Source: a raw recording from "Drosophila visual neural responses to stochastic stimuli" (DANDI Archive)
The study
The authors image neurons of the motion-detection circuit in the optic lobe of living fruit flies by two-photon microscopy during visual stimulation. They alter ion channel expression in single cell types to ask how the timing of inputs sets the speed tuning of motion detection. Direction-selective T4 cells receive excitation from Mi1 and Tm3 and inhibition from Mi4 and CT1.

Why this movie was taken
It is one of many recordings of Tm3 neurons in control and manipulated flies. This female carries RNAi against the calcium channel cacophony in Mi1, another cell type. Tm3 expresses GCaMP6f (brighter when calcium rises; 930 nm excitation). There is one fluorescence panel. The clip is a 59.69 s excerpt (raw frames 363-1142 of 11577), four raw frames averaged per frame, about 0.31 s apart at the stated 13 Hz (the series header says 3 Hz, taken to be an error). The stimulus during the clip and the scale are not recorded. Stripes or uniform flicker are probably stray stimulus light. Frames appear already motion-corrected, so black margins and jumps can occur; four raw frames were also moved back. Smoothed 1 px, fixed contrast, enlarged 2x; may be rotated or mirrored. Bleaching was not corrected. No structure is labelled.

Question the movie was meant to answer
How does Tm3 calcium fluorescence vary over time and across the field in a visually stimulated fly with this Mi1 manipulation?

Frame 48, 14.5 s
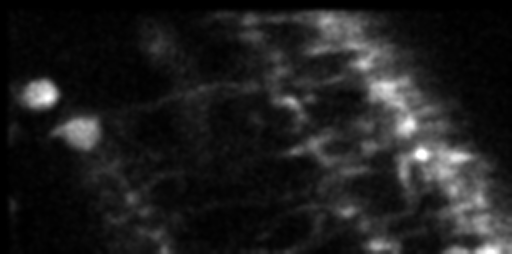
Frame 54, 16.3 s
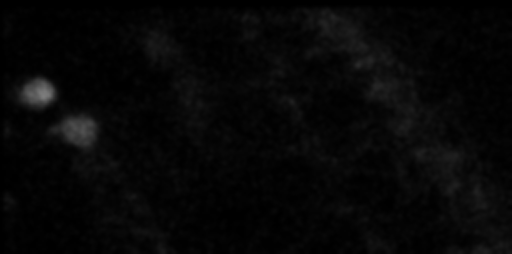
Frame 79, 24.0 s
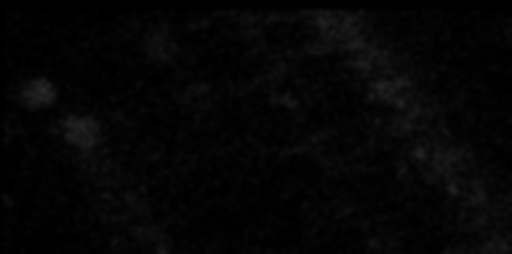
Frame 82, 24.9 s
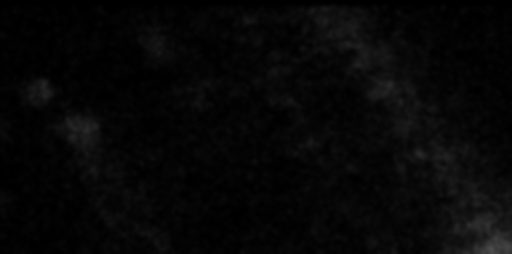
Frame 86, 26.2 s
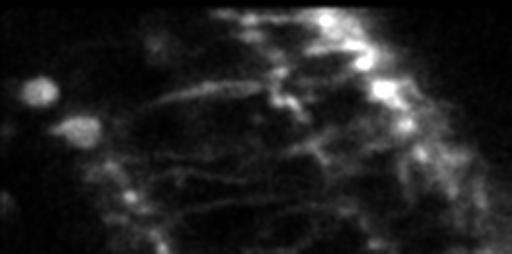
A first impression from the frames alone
Distal and proximal Tm3 compartments swap order between sweeps, and the lower neurites seem lit from opposite ends. Seen: at 13.5 s (downward sweep) the lower distal beads and the distal stretches of crossing neurites are lit while the lower intermediate and proximal arbors are still dark. At 25.5 s (upward sweep) the lower proximal and intermediate arbors, with the proximal stretches of neurites, are lit while the distal beads are dark. At 32.6 s (upward again) beads, neurites and proximal arbors light within one frame. Inference: if these are the same neurites, calcium entry is compartmentalized by layer in a stimulus-dependent way, for instance by separate local inputs or inhibition in distal and proximal layers. If they are different cells cut obliquely, the beads map other visual positions and the edges had several axes. The notes favour the second reading but did not compare the partly lit neurites.

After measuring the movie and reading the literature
Layer order swap probably reflects different cells
In one fly, the outer and inner layers of these visual neurons do swap which lights first when the sweep reverses, most likely because the imaged slice shows different cells looking at different places, although two short fibres near the inner arbors could not be assigned to particular cells.

The test that would settle cell identity, sparse labelling or a z-stack, cannot be run on this recording, and the stimulus is unknown. What follows is therefore a likely reading, not proof.

The swap is real. Lower distal beads lead the lower proximal arbors by 0.47 and 0.46 s in two of six events (f45, f173) and trail by 0.58 s in a third (f84). In the other three the lag is +0.03, +0.17 and -0.02 s. Image shifts are small. Averaging four 77 ms scans cannot reverse a half-second lag, though it can blur the steps of 0.1-0.3 s discussed below, and a single plane with axial blur can mix cells.

Five of the six events behave like two-way sweeps along two axes: two mirror pairs (r=-0.83, -0.84) and a repeat (r=0.92). The first is almost synchronous. Half the sum of a mirror pair isolates any delay built into the tissue: it is 0.00 s for the distal layer. The lag thus follows position in the visual field. On the second axis the distal-proximal lag itself does not mirror well (+0.17 against -0.02 s).

Are the half-lit fibres the same? At f45 fibres N2 and N3 are bright while N4 and N5 are at 0.17-0.18; at f84 N2 and N3 are dark and N4 and N5 at 0.19 and 0.33. They follow separate paths. N2 varies by at most 0.18 s along its length in six of six events, and N3's three distal stretches follow the distal beads in five of five moving events. So these fibres do not light from alternate ends. N3's proximal end does depart by 0.2-0.3 s in two events.

Three results weaken the account. N4's half-rise is closer to distal than to intermediate beads in four of five events, although it seems to run into an intermediate bead. Forty-two percent of distal pixels do have an inner match in the plane within 0.1 s. And mirror symmetry cannot distinguish different cells from one cell whose layers view different places.

In another fly cut along its columns, outer and inner segments match in order (residual r 0.55-0.92), though one of four hand-picked pairs did not. In a fly with a similar section the sign reversed in one of three events. The control fly was inconclusive.

The nearest paper opened, PMC5435463, concerns Mi1-Tm3 offsets in EM; the source paper could not be read. Ordinary retinotopy remains the best reading.

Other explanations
(a) Layer-specific receptive-field positions within single Tm3 cells (about 10%). For: antisymmetric steps between N4/N5 and beads 4/5, and N0 end lagging N0 middle by 0.25-0.28 s in E2 and E6. Against: N2 near-uniform in 6 of 6 events; N0 middle and the arbor join agree within 0.14 s in 6 of 6; aligned fly matches by position. The mirror test cannot separate this from (main), since both predict reversing signs.
(b) Direction-gated layer inhibition (about 5%). Not tested; needs a mirror-symmetric delay, less simple than position.
(c) Fixed layer delay (about 2%). Against: sign reverses, even term 0.00 s, E1 within 0.05 s between layer averages. Caveat: E1 rises within about one frame, and bead4 is only at 0.54 of peak at f4 when N4 is at 1.0.
(d) Acquisition or processing artefact for the main swap (about 1%). A raw frame lasts about 77 ms, and averaging four frames cannot reverse a 0.5 s lag.

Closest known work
Nearest opened: PMC5435463 (passages), the EM connectome of T4 inputs. It re-examines a reported Mi1-Tm3 field offset and can neither confirm nor refute it. Same: Tm3 and field position in this circuit. Differs: offset between cell types by EM, not between layers in calcium imaging. Left as new: only the description of this layer swap in this recording.
PMC7485980 (opened in passages): serotonin receptors and L2/T1 cells; no Tm3 layer order in the passages seen.
PMC7655108 (not opened): subcellular channel distribution; a lead only. PMC6823504 (not opened): timing below the frame rate; method only.
Retinotopic columns in the medulla are established knowledge, not taken from an opened paper.

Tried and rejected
Drift and saturation. Fixed layer latency. An earlier argument that 0 of 34,193 inner pixels match the median distal point was dropped as too strong: per pixel, 42% of distal pixels do have a match within 0.1 s. Paths N1 and N6 jump between fibres near x 250-260 and were not used. Background-subtracted times near beads had outliers above 0.5 s and were not used. E4/E5 of rec_15983131 have two humps and were not used. Correlation matching in rec_15982753 failed (residual r about 0). Eight further literature searches are checks.

